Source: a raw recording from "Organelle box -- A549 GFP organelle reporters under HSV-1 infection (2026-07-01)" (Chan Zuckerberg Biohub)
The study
Live human lung adenocarcinoma cells (A549), each well carrying one GFP-tagged organelle marker, are left uninfected or given mCherry-tagged herpes simplex virus 1 (HSV-1) at MOI 3 and imaged every 3 h on a spinning-disk confocal.

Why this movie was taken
It is one of 16 infected fields (well B6) with GFP-tagged CLTA, a marker for clathrin-coated vesicles; 9 uninfected fields (well A6) are the control. The collection records organelles and cell state over time with and without virus. This field was not chosen for what it shows and may be uneventful. Four panels of one field: top left, CLTA-GFP (maximum projection, perhaps not the cells' whole depth); top right, label-free phase, one plane; bottom left, the virus's mCherry, which fills infected cells, one plane; bottom right, Hoechst (DNA), one plane. Seven frames, at 0, 3, 6, 9, 12, 15 and 18 h after virus was added; 0.351 µm per pixel. Cells can move, divide or detach unseen between frames. Fluorescence is at fixed contrast, gamma 0.7, and the brightest parts can saturate. Bleaching, drift and focus are uncorrected. Fields of one well may overlap.

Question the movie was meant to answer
Do the CLTA-GFP signal, cell shape, nuclei and viral mCherry change over 18 h after virus is added and, if so, when and in which cells?

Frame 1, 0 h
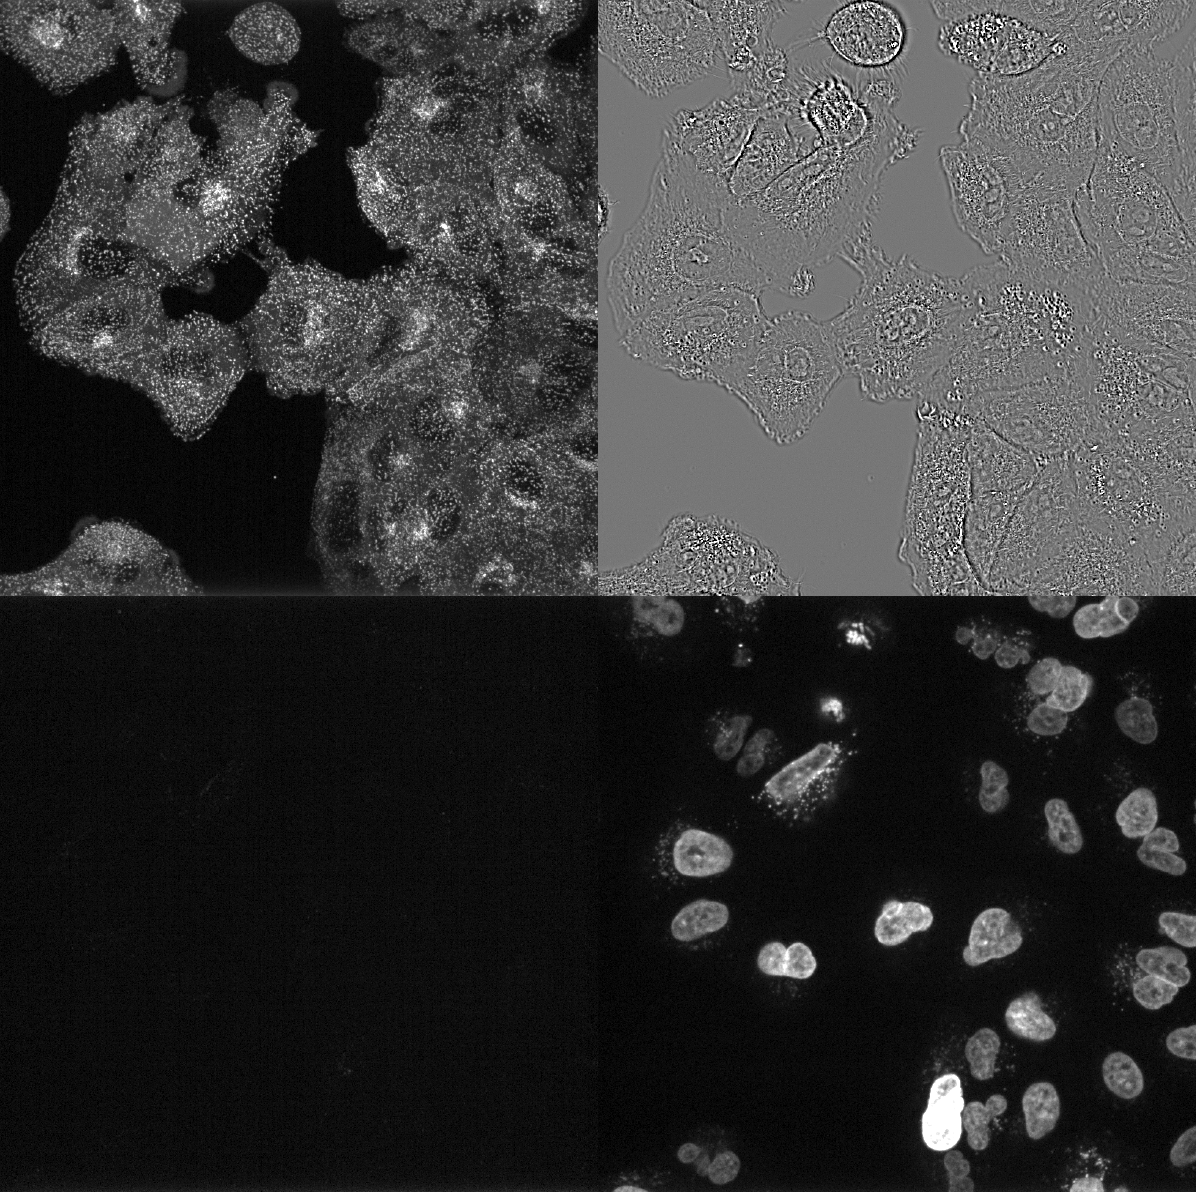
These A549 lung epithelial cells are running normal clathrin traffic, with no sign yet of viral gene expression. CLTA, a clathrin light chain, binds the heavy chains that assemble into coats, which bud cargo from the plasma membrane and from the trans-Golgi network and endosomes. CLTA-GFP shows both pools: hundreds of fine puncta scattered over each cell, probably mostly surface pits and vesicles, and a dense cluster beside many nuclei, where the Golgi and recycling endosomes normally sit. A dimmer haze between puncta is probably unassembled, cytosolic clathrin.

HSV-1 is known to enter by membrane fusion or endocytosis, deliver its DNA to the nucleus, and later use Golgi and endosomal membranes for envelopment, so infection could disturb this traffic. Viral mCherry is essentially at background, as expected before the incoming genomes are expressed.

Most cells are flat and spread, joined into sheets with open gaps. The culture was not uniform beforehand: many nuclei are lobed or clustered, one is exceptionally Hoechst-bright, and two rounded cells hold compact, bright DNA, either mitotic or dying. Hoechst specks around some nuclei could be dye in lysosomes or extranuclear DNA. Such irregularities at 0 h cannot be credited to viral replication.

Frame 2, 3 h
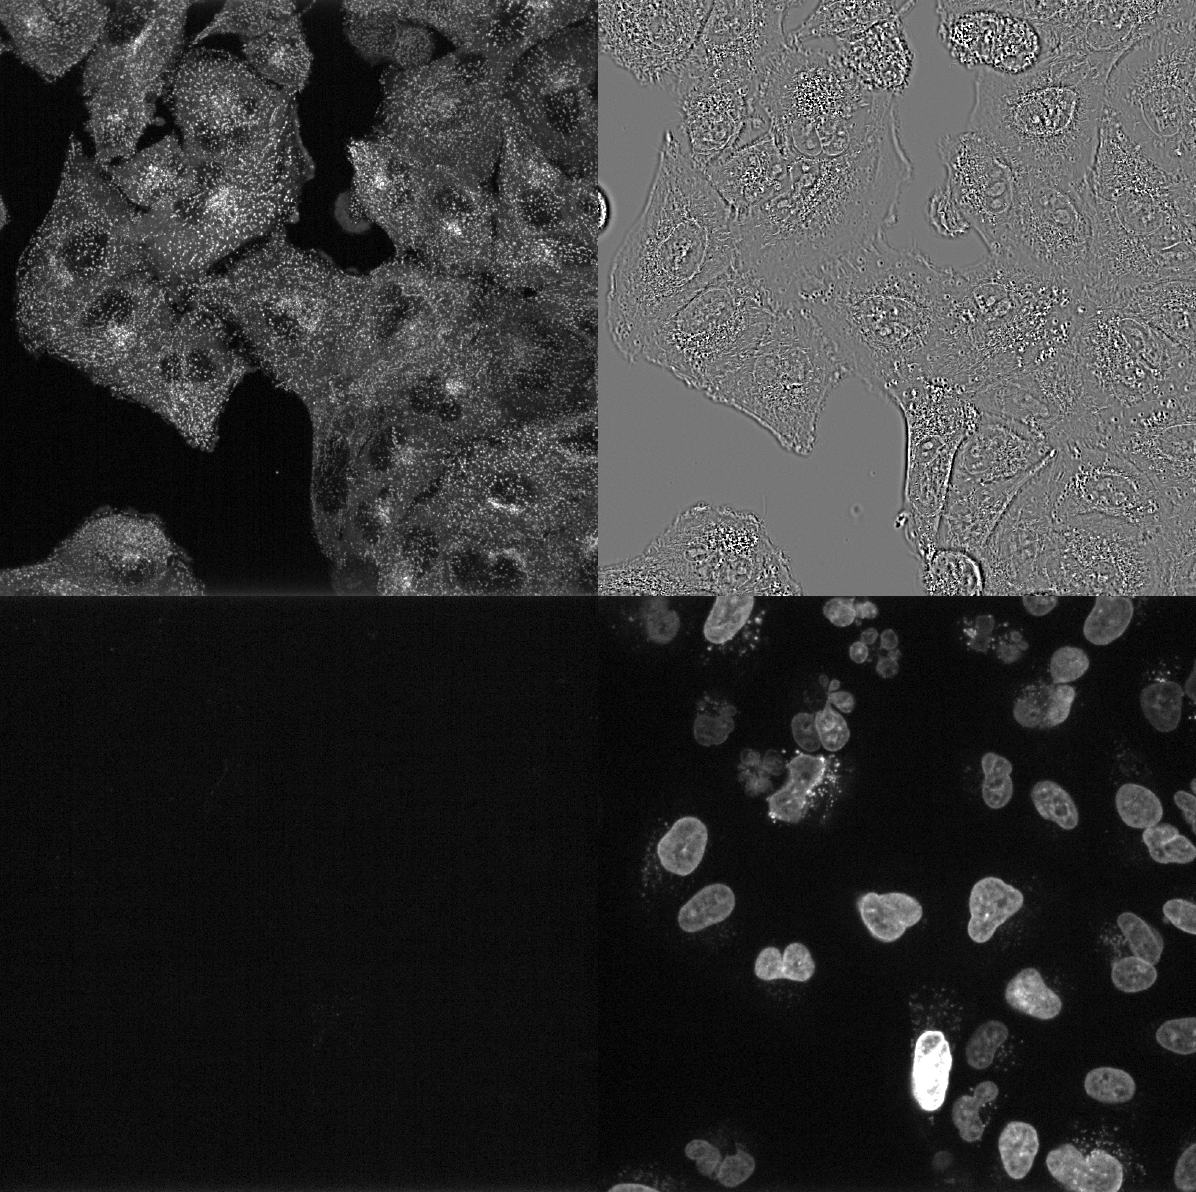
The cells carry on with clathrin traffic, migration and spreading, and no infection phenotype is evident at 3 h. CLTA-GFP still marks scattered puncta and perinuclear clusters, so coat assembly has not visibly collapsed. Viral mCherry remains at background; genomes may already be in nuclei, since early HSV-1 transcription can start within hours, but reporter protein needs time to build up and mature.

The clearest change is near the two rounded cells. Their compact DNA is gone, and in the same area a flat cell and a granular, compact neighbour contain clusters of small, separate nuclei. This favours the mitotic reading: they probably left a faulty division and re-formed envelopes around scattered chromosomes. Migration could also have replaced them between frames. Similar clusters existed at 0 h, so this looks like pre-existing division error rather than viral damage.

The sheet has closed the small gap in the left-hand island, and a nearby rounded body without detectable DNA is probably a bleb or cell fragment.

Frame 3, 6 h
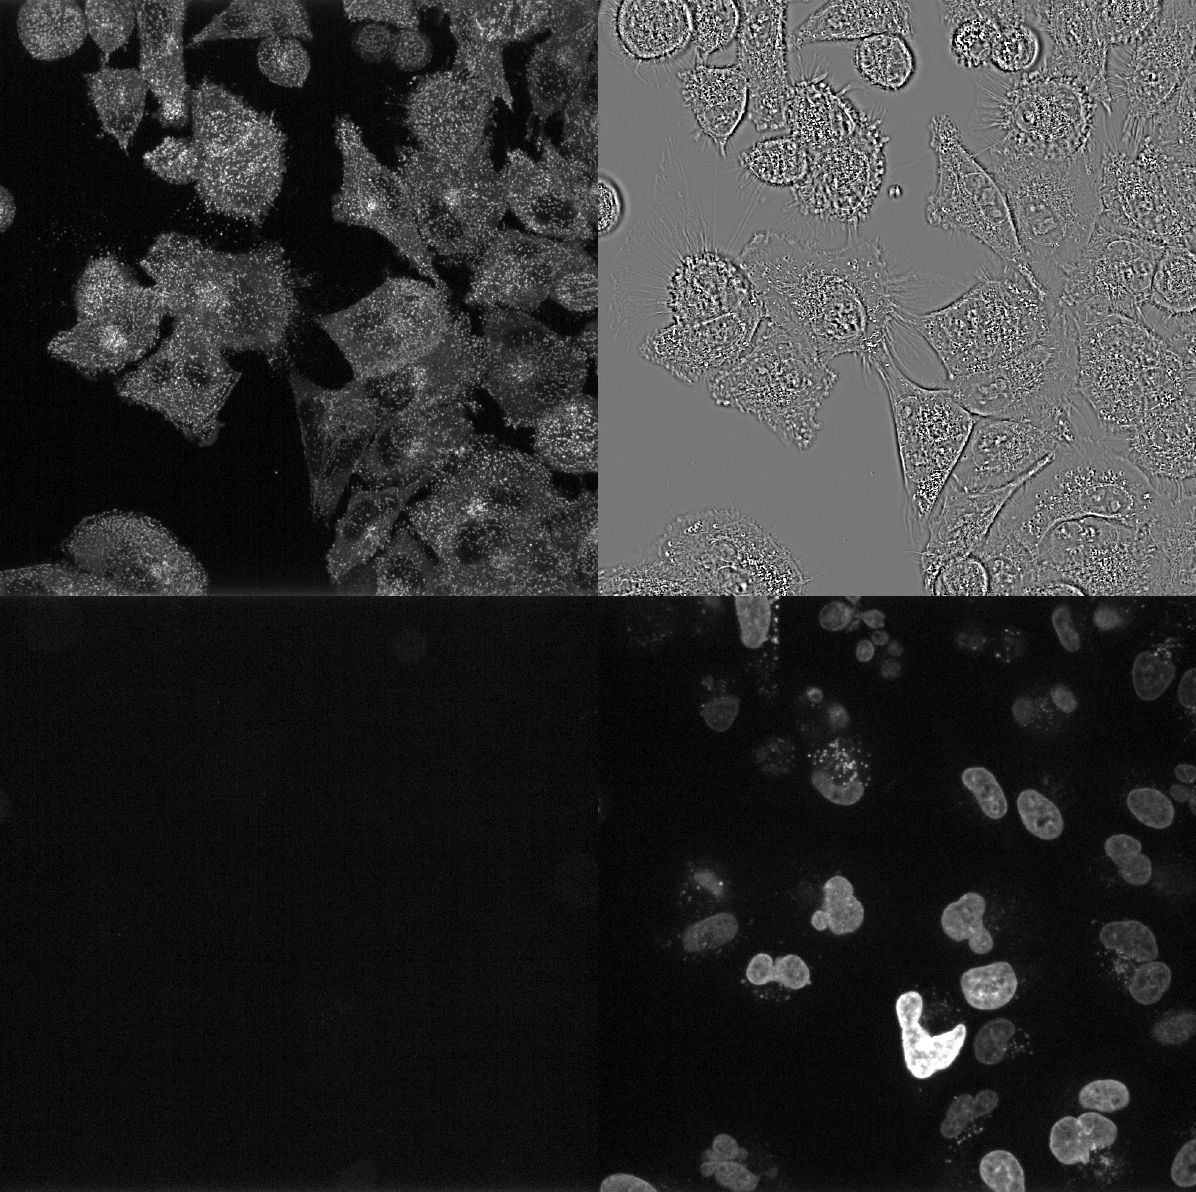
The sheet is losing its spread, joined form: between 3 and 6 h many cells contract and pull apart, and several round up, mostly on the left and along the top, so cell cover falls from about 78% to 64% of the field. Thin retraction fibres still tether them to the ground they held, so cell bodies are shrinking faster than adhesions release. CLTA-GFP dots remain in the newly emptied gap, probably clathrin structures on membrane left behind. In three uninfected fields cells keep spreading and gaps close over the same hours, so shared imaging stress is an unlikely cause and early HSV-1 cytopathic effect the probable one. The mechanism is not reported here; in Vero cells the viral protein ICP0 reaches the cytoplasm at about this time and dismantles microtubules [PMC2882321].

Coat assembly persists, since puncta still cover the cells, while compact perinuclear clusters become fewer and less distinct; rounding stacks puncta in the projection, so Golgi dispersal is unproven. Viral mCherry is barely above background in a few rounded cells, probably first expression, because rounded mitotic cells in uninfected wells show none. The Hoechst-brightest nucleus bends into a V as its cell changes shape, and nuclei dimming in rounded cells may be leaving the focal plane.

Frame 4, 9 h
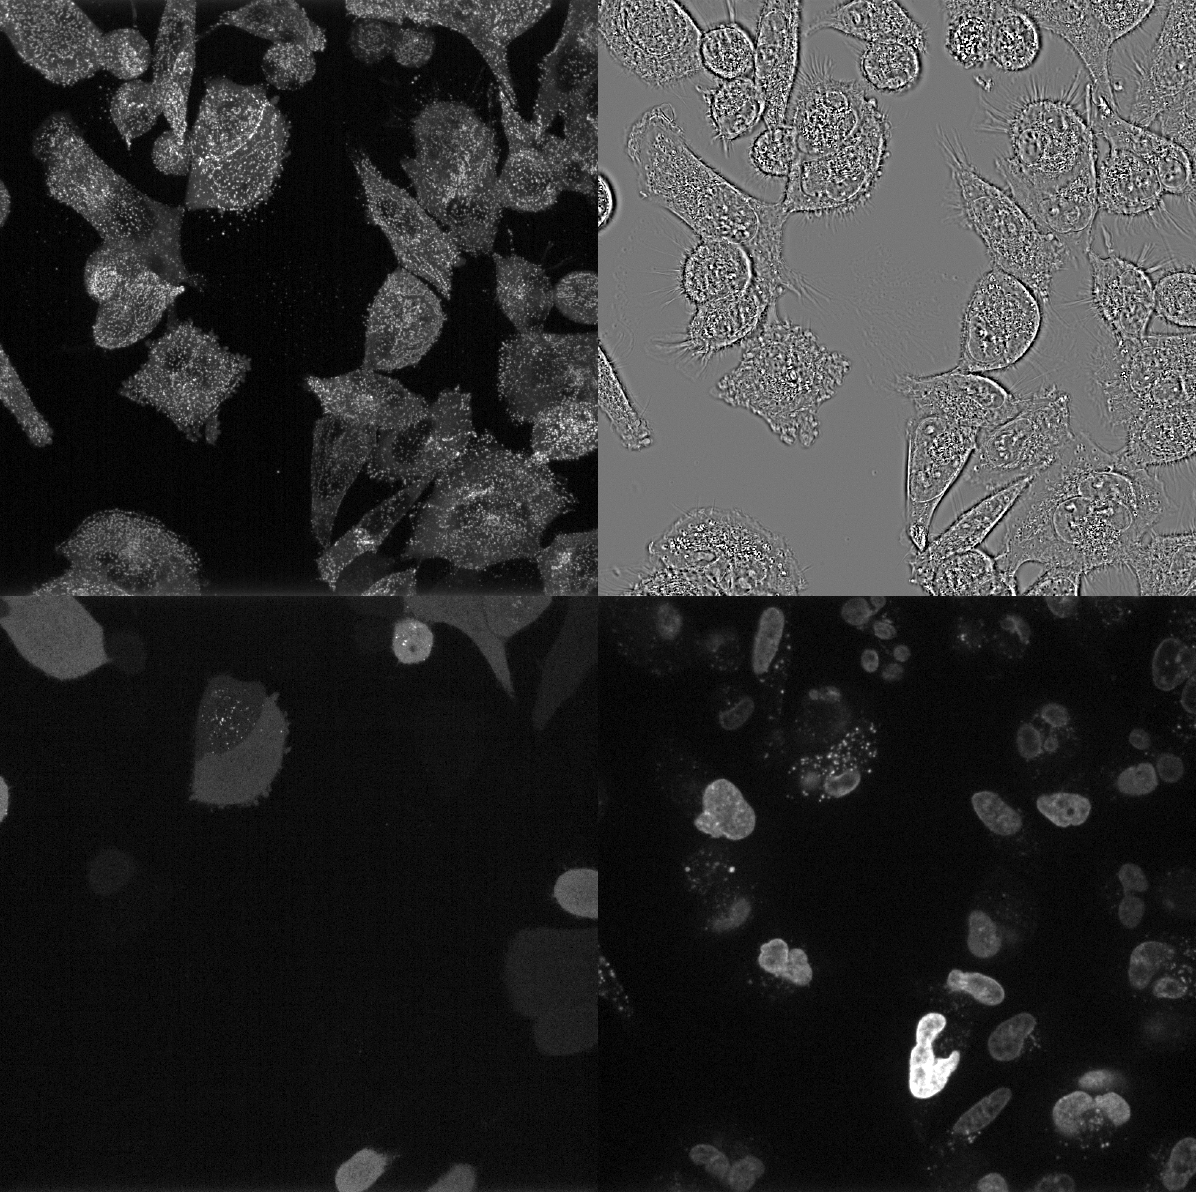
Viral gene expression is now unmistakable in a minority of cells: mCherry fills roughly ten, about a quarter of the cell-covered area, while most stay near background. Such spread is expected: with a common protocol, onset within a culture can vary by more than 3 h even at MOI 5 [PMC5671993]. Several bright cells lie where faint signal appeared at 6 h.

Shape does not track the reporter. Many mCherry-negative cells contract and separate, breaking up the right-hand sheet, while some positive cells along the top remain spread. Uninfected sheets keep closing over this interval, and only scattered cells there round, some of them to divide, so contraction probably belongs to infection and precedes detectable mCherry in many cells.

Clathrin coats persist in most cells, positive or negative, but compact perinuclear clusters are scarcer; some cells instead show short streaks, suggesting trans-Golgi or endosomal rearrangement. A bright mCherry cell at the bottom has mostly diffuse CLTA-GFP, but it was already hazy and round at 3 h, before any reporter, so this is not a consequence of late expression.

In the positive pair near the top, one nucleus looks dim and rim-stained, possibly because viral replication compartments displace chromatin; focus is an alternative.

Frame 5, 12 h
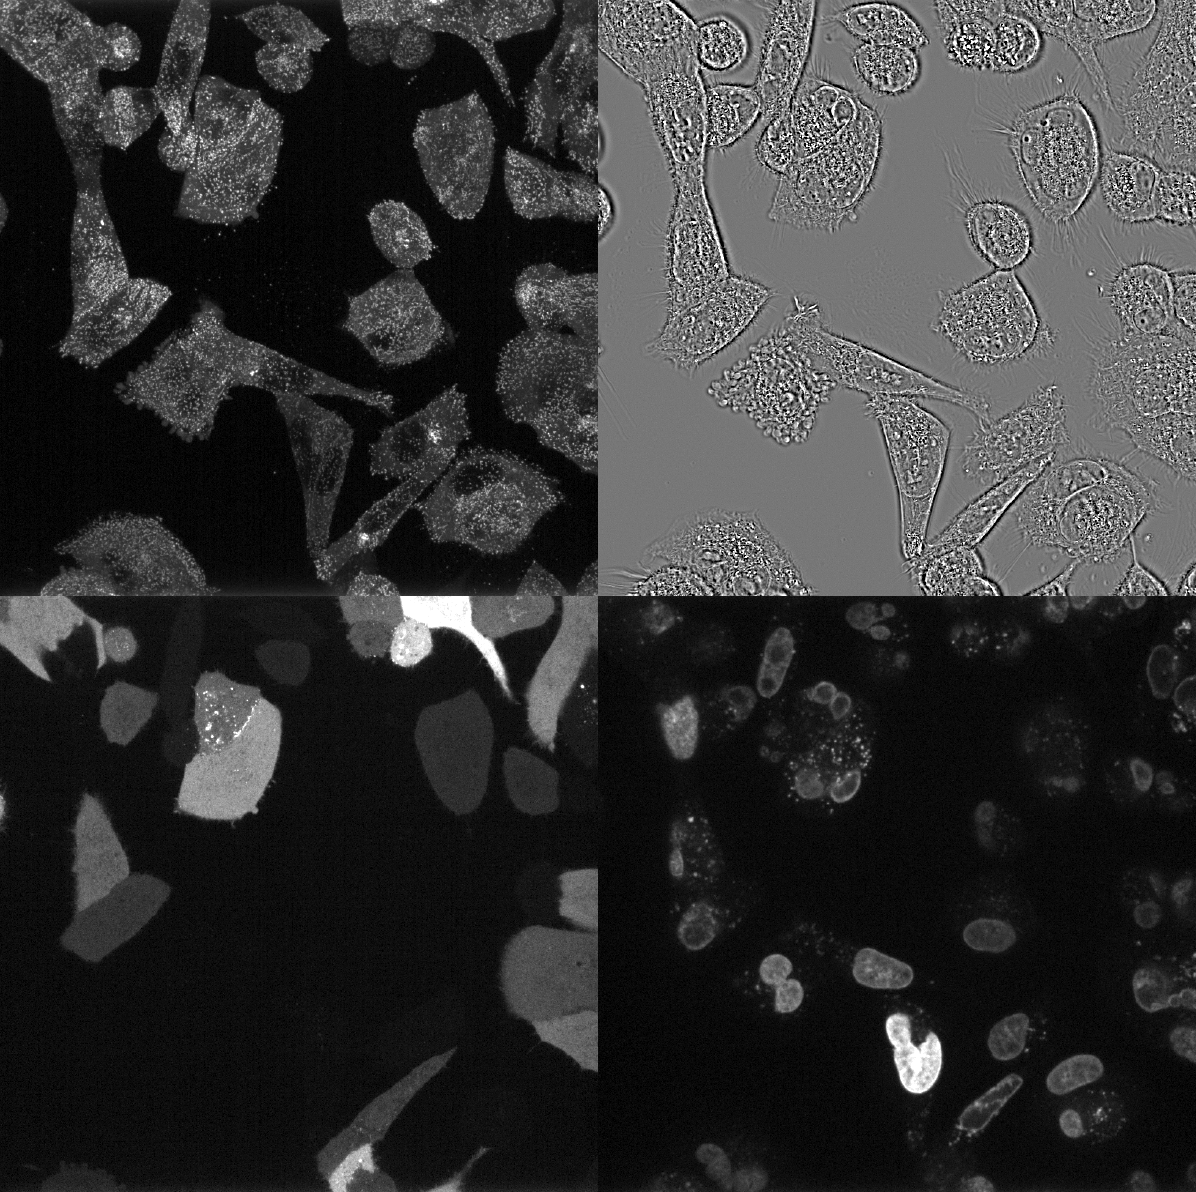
Viral gene expression is spreading and strengthening: roughly twice as many cells now hold mCherry, covering more than half of the cell area, and one along the top already saturates the display. Late onset in newly positive cells probably reflects uneven timing after entry; secondary infection is possible.

Nuclear change now tracks the reporter better than shape does. In the newly positive spindle cell near the bottom and a faintly positive elongated cell near the top, previously filled nuclei now show Hoechst at the rim and a dark interior. In other cells, growing viral replication compartments push chromatin to the nuclear periphery [PMC6832731], and uninfected nuclei of the same age stay mostly evenly filled, so focus alone is a poor explanation. Several mCherry-negative cells keep smooth, evenly filled nuclei.

Two left-hand cells, apparently rounded at 9 h, are now spread and positive, so rounding can reverse, whereas an mCherry-negative cell nearby is heavily blebbed.

Clathrin coats persist throughout, and the spindle cell keeps a tight perinuclear cluster, so early expression does not require its loss.

In the positive pair near the top, mCherry puncta brighten and line the shared border, perhaps endolysosomal uptake or material trapped at the contact.

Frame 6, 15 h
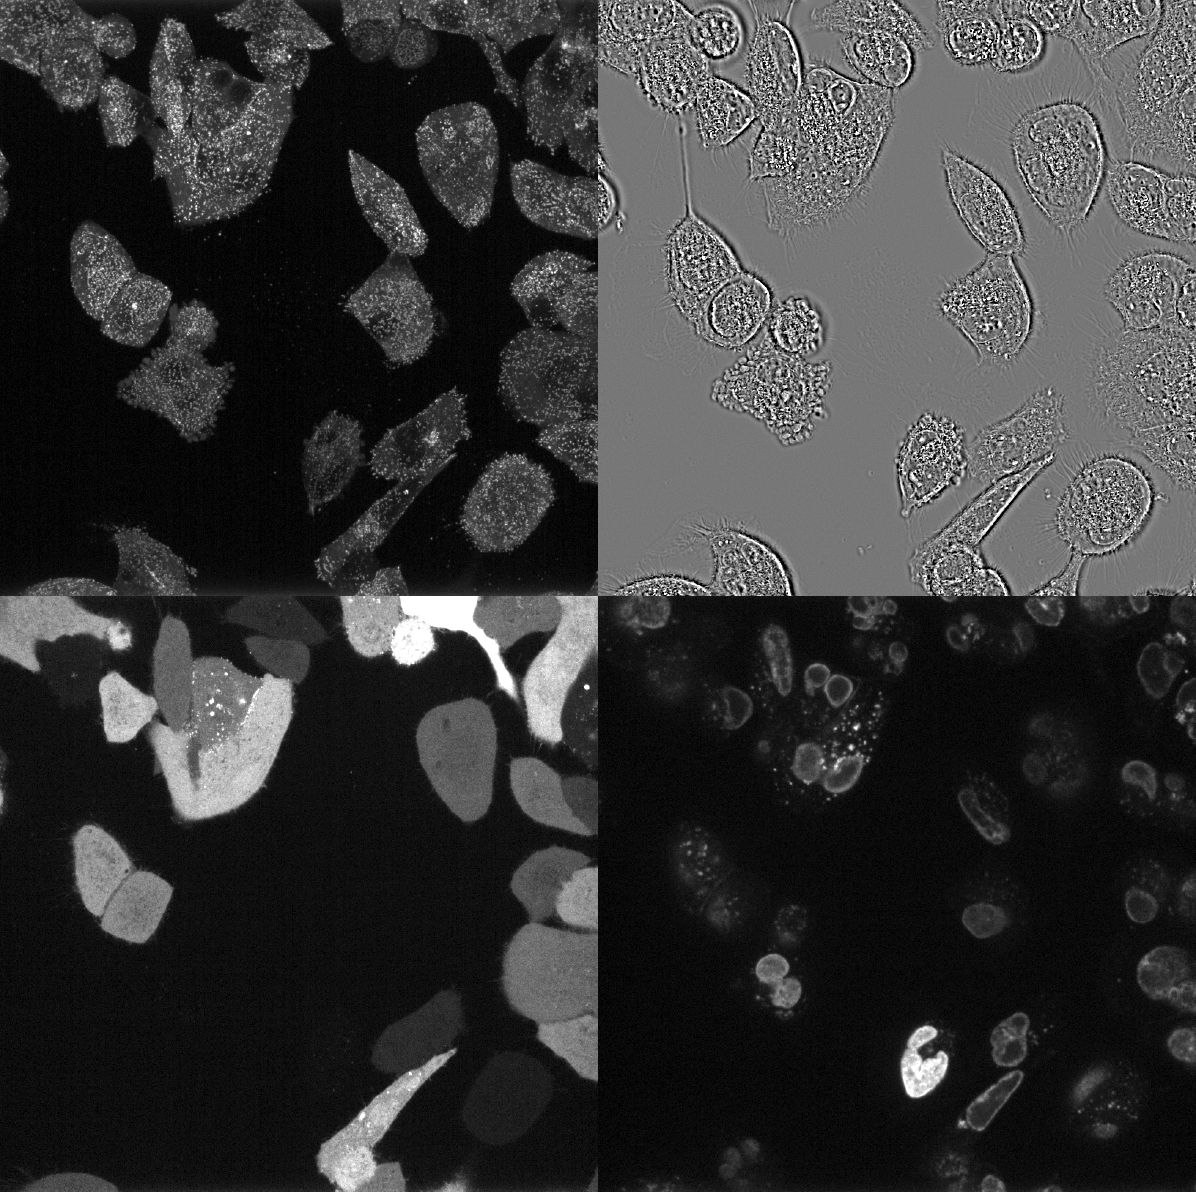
Viral gene expression now reaches most cells, with mCherry over about four fifths of the cell area. Two neighbours of the spindle cell at the bottom rise from the edge of detection to faint mCherry, one as it rounds. In the left-hand pair, the dimmer cell catches up with its partner while both contract into ovals, trailing a long tether toward the upper-left island. This favours staggered onset after entry, though local spread remains possible.

Shape is still a poor guide to reporter level. The cell with the brightest nucleus shrinks, an elongated neighbour apparently retracts into a ball, and a flat cell at the lower left pulls in, leaving fibres, all without clear mCherry, while another negative cell respreads from round to spindle.

That respread cell's nucleus now has a sharp Hoechst rim and paler interior. Rim-stained nuclei have become common in this field but not in uninfected ones, so it is probably infected with reporter expression late or failing. The positive spindle cell keeps its rim.

Clathrin puncta persist, but the spindle cell's compact perinuclear CLTA cluster has loosened as its mCherry rises, consistent with later trans-Golgi or endosomal dispersal. Its newly positive neighbour keeps a tight cluster, so the change is not uniform.

